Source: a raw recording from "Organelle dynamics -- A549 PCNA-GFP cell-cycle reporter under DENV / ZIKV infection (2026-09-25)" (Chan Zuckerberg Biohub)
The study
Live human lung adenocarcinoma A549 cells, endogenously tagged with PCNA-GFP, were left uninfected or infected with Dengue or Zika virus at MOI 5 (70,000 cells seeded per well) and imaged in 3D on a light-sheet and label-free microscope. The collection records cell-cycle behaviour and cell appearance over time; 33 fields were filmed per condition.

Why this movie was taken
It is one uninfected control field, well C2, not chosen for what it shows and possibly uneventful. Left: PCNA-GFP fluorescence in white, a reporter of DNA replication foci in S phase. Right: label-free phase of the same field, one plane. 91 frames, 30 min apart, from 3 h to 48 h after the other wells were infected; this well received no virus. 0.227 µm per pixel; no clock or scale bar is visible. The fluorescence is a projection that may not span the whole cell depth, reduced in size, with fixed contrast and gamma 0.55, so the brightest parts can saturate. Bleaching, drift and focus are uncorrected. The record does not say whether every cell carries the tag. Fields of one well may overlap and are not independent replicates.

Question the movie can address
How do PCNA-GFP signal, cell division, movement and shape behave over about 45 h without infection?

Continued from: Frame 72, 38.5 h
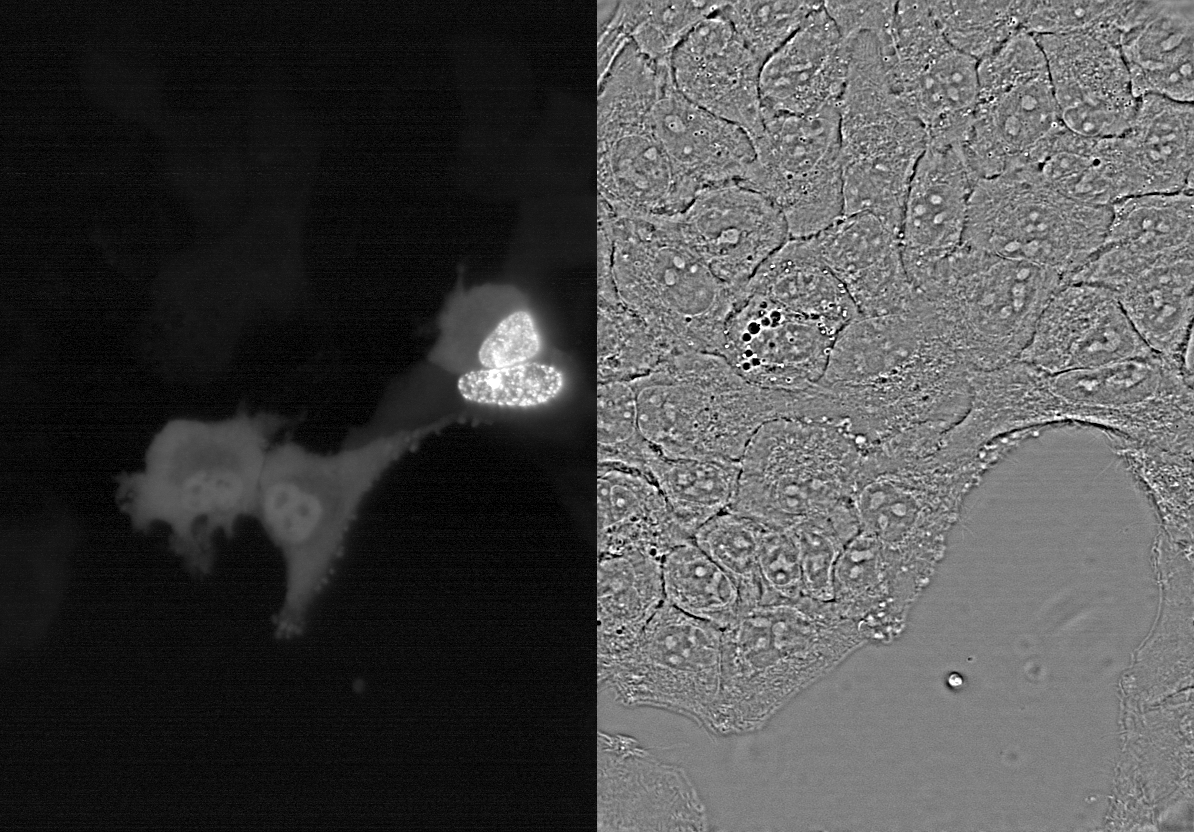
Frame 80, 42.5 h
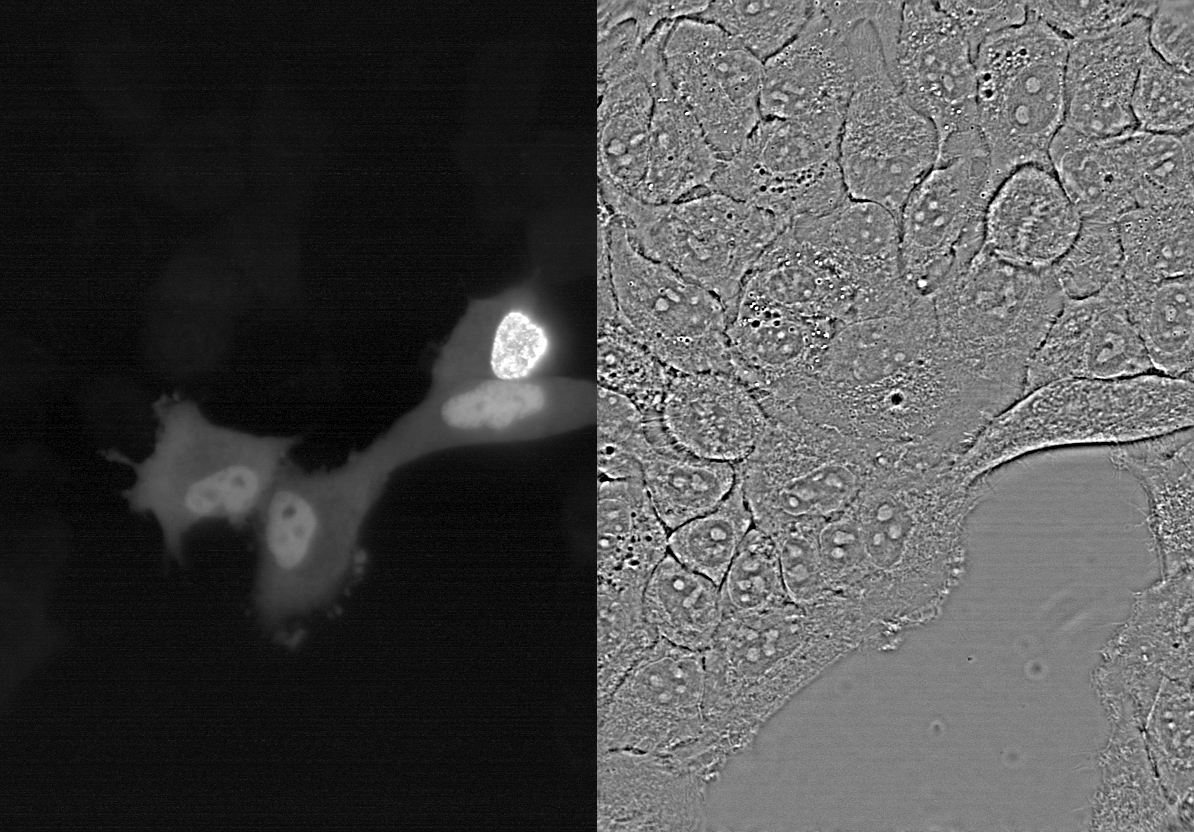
The middle PCNA-GFP cell finishes S phase and is now caught entering mitosis. Its coarse foci shrink to a few isolated spots by 40 h and are almost gone by 40.5 h, as the last replication sites finish and clamps unload. PCNA is then even around intact nucleoli until 42 h. Visible S phase thus took about 15–16 h, longer than the lower cell's 13 h, and G2 about 1.5–2 h. By 42.5 h the nuclear signal is dimmer and ragged-edged while the cytoplasm brightens, so the envelope has probably just ruptured and PCNA is still escaping. The cell thickens into a spindle-shaped body along the free edge but has not fully rounded.

The upper nucleus keeps a bright rim and coarser clusters, consistent with later S phase. The daughters gain nuclear PCNA and larger nuclei without foci, fitting early G1.

Two unlabelled cells also round by 42.5 h, each with a probable metaphase plate, and the island's lower tip meets a neighbouring patch of cells.

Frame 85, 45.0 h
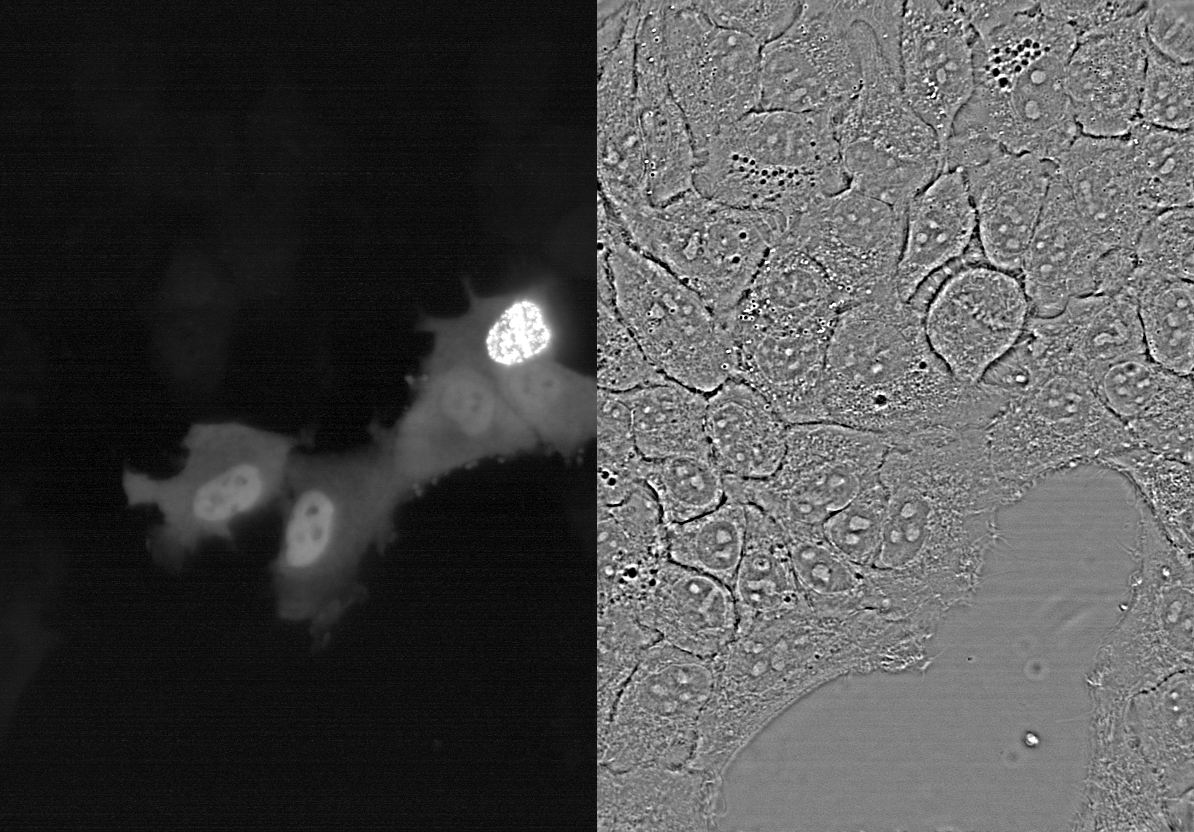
The middle PCNA-GFP cell has completed mitosis, and its daughters are rebuilding their nuclei as they spread. By 43 h it had rounded on retraction fibres with PCNA throughout, supporting envelope rupture at 42.5 h. Two daughters were separate by 43.5 h, so rupture to cleavage again took roughly an hour. They flatten quickly along the free edge; faint nuclei appear at 44 h and nucleolar gaps become clearer by 45 h. PCNA import is therefore under way but still weak, repeating the first division's sequence.

The upper nucleus remains in S phase about 16 h after onset, longer than either neighbour. Its foci become coarser, with wider dark gaps, as expected when replication concentrates in late-firing heterochromatin. The first division's daughters hold stronger nuclear PCNA without foci, consistent with continuing G1.

In the unlabelled sheet, both cells with probable metaphase plates had apparently divided by 43 h. Another rounds on retraction fibres at 44.5 h and shows a probable plate by 45 h.

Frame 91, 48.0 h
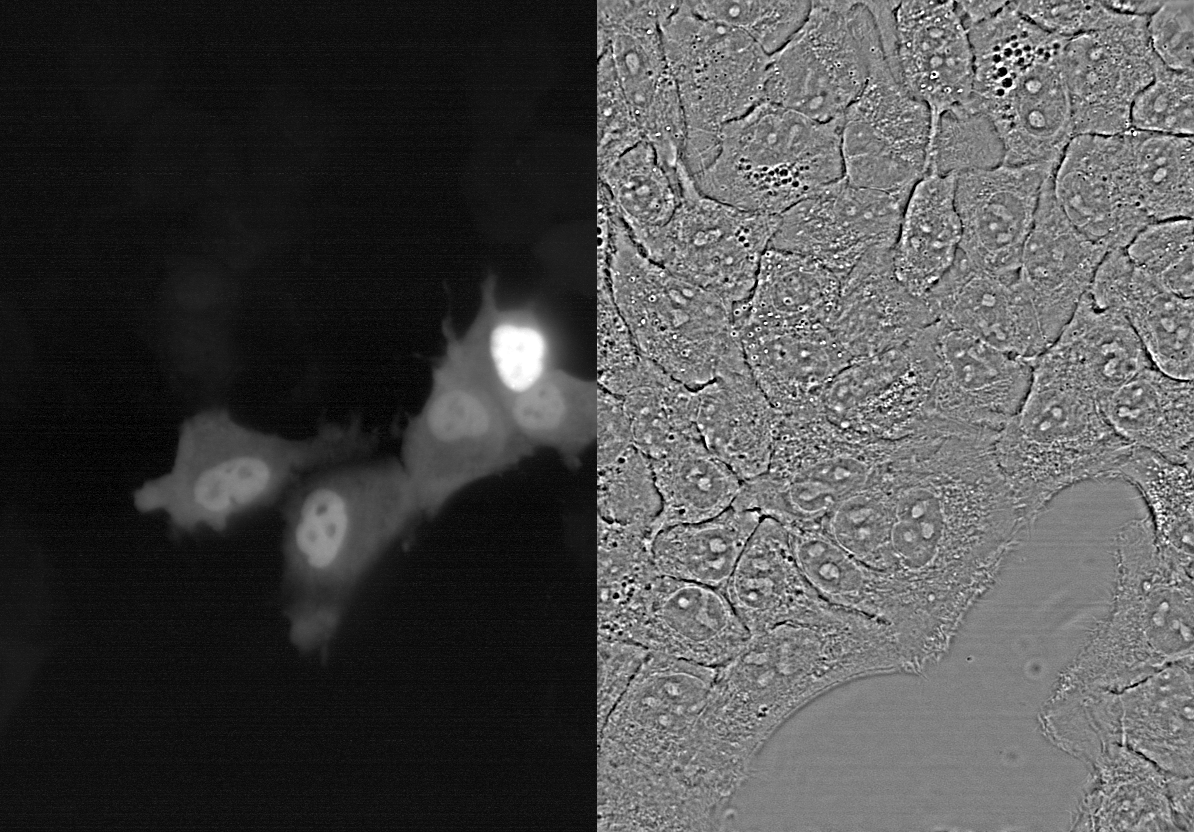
The upper PCNA-GFP cell is finishing DNA replication and probably entering G2. Its coarse foci remain separate until 46 h, then the gaps between them fill at 46.5 h. By 47–48 h PCNA is nearly even around the nucleolar gaps, as expected when clamps unload into the soluble pool, although saturation could hide a few last spots. Visible S phase thus lasted about 18 h, against about 13 and 15–16 h in its neighbours, so S-phase length differs between these cells even without virus.

The middle cell's daughters continue importing PCNA, and their nucleoli stand out more clearly. The first division's daughters still lack foci about 11 h after cleavage, consistent with continuing G1.

The unlabelled cell with the probable plate stays round at 45.5 h and has divided by 46 h into two flat cells with separate nuclei. A vesicle-bearing neighbour then shows condensing chromosomes at 46 h, rounds at 46.5 h, is two blebbing daughters at 47 h and has flattened by 47.5 h, a complete mitosis within about an hour and a half. Meanwhile the facing patch extends a thin lamella into the open gap, narrowing it through migration.

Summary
These uninfected A549 cells form a sheet that keeps growing through unsynchronised division while cells migrate along and into open space. PCNA, the clamp for replicative polymerases, is soluble in the nucleus outside S phase, concentrates at replication sites during S phase, and spreads through the cell at mitosis. Three cells showed parts of this cycle. The lower cell gained foci at 20 h, lost nearly all by 33–33.5 h, entered mitosis by 36.5 h and had divided by 37 h. The middle cell gained foci at 25 h, cleared nearly all by 40.5 h, began releasing PCNA at 42.5 h and had divided by 43.5 h. The upper cell entered S phase at 28.5–29 h and was nearly finished by 47–48 h, undivided. Daughters rebuilt nuclei and re-imported PCNA within about an hour or so, without visible foci afterwards. Unlabelled cells rounded and divided throughout, usually within about an hour, though one vesicle-rich cell stayed round for at least two. Migration and spreading shrank the open gap from about a third of the field to about a tenth.

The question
The movie answers it partly. PCNA behaviour is clear in the three tagged cells: even at 3 h, focal in the lower cell at 21 h and in the other two at 33 h, escaping the middle nucleus at 42.5 h, and back in daughter nuclei by 48 h. Mitotic cells round on retraction fibres, then flatten and rejoin the sheet; edge cells stretch along the free margin. Typical cycle times remain unknown: only three cells are strongly labelled, none completes a full division-to-division cycle, and fine early foci may be missed. Unlabelled divisions rest on shape and, in several, chromosome outlines in phase. Without infected fields, it shows nothing about viral effects.

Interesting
1. Visible S phase lasted about 13, 15–16 and 18 h, longer in cells that entered later. The difference is fairly certain, but the trend is probably chance: in two other control fields of this well, four cells that entered S phase at about 4–17 h took about 15–16.5 h. G1 varied more. Two daughters there showed foci 4–5 h after division, whereas cells here stayed without foci for at least 17–25 h. Lineage tracking with EdU labelling, at several seeding densities and light doses, would show what sets each phase.

2. Projected nuclear PCNA in the lower cell roughly tripled between early in the movie and G2, and began climbing hours before its first foci. Its two daughters together later showed about as much as their mother, so division probably halves the amount per cell. In other work PCNA is scarce in early G1, peaks in S phase and stays abundant [PMC11311332]. I am moderately sure, but nuclear thickness, projection and saturation confound the size of the change. Integrated, unsaturated 3D intensity per nucleus would test it.

3. Some unlabelled cells hold clusters of dark vesicles, prominent at 48 h, and one early cluster seemed to be shared between daughters. They could be lipid droplets or vacuoles; their identity is a guess. Neutral-lipid and lysosomal dyes with lineage tracking would tell, and this baseline matters because flaviviruses alter lipid droplets in other work.

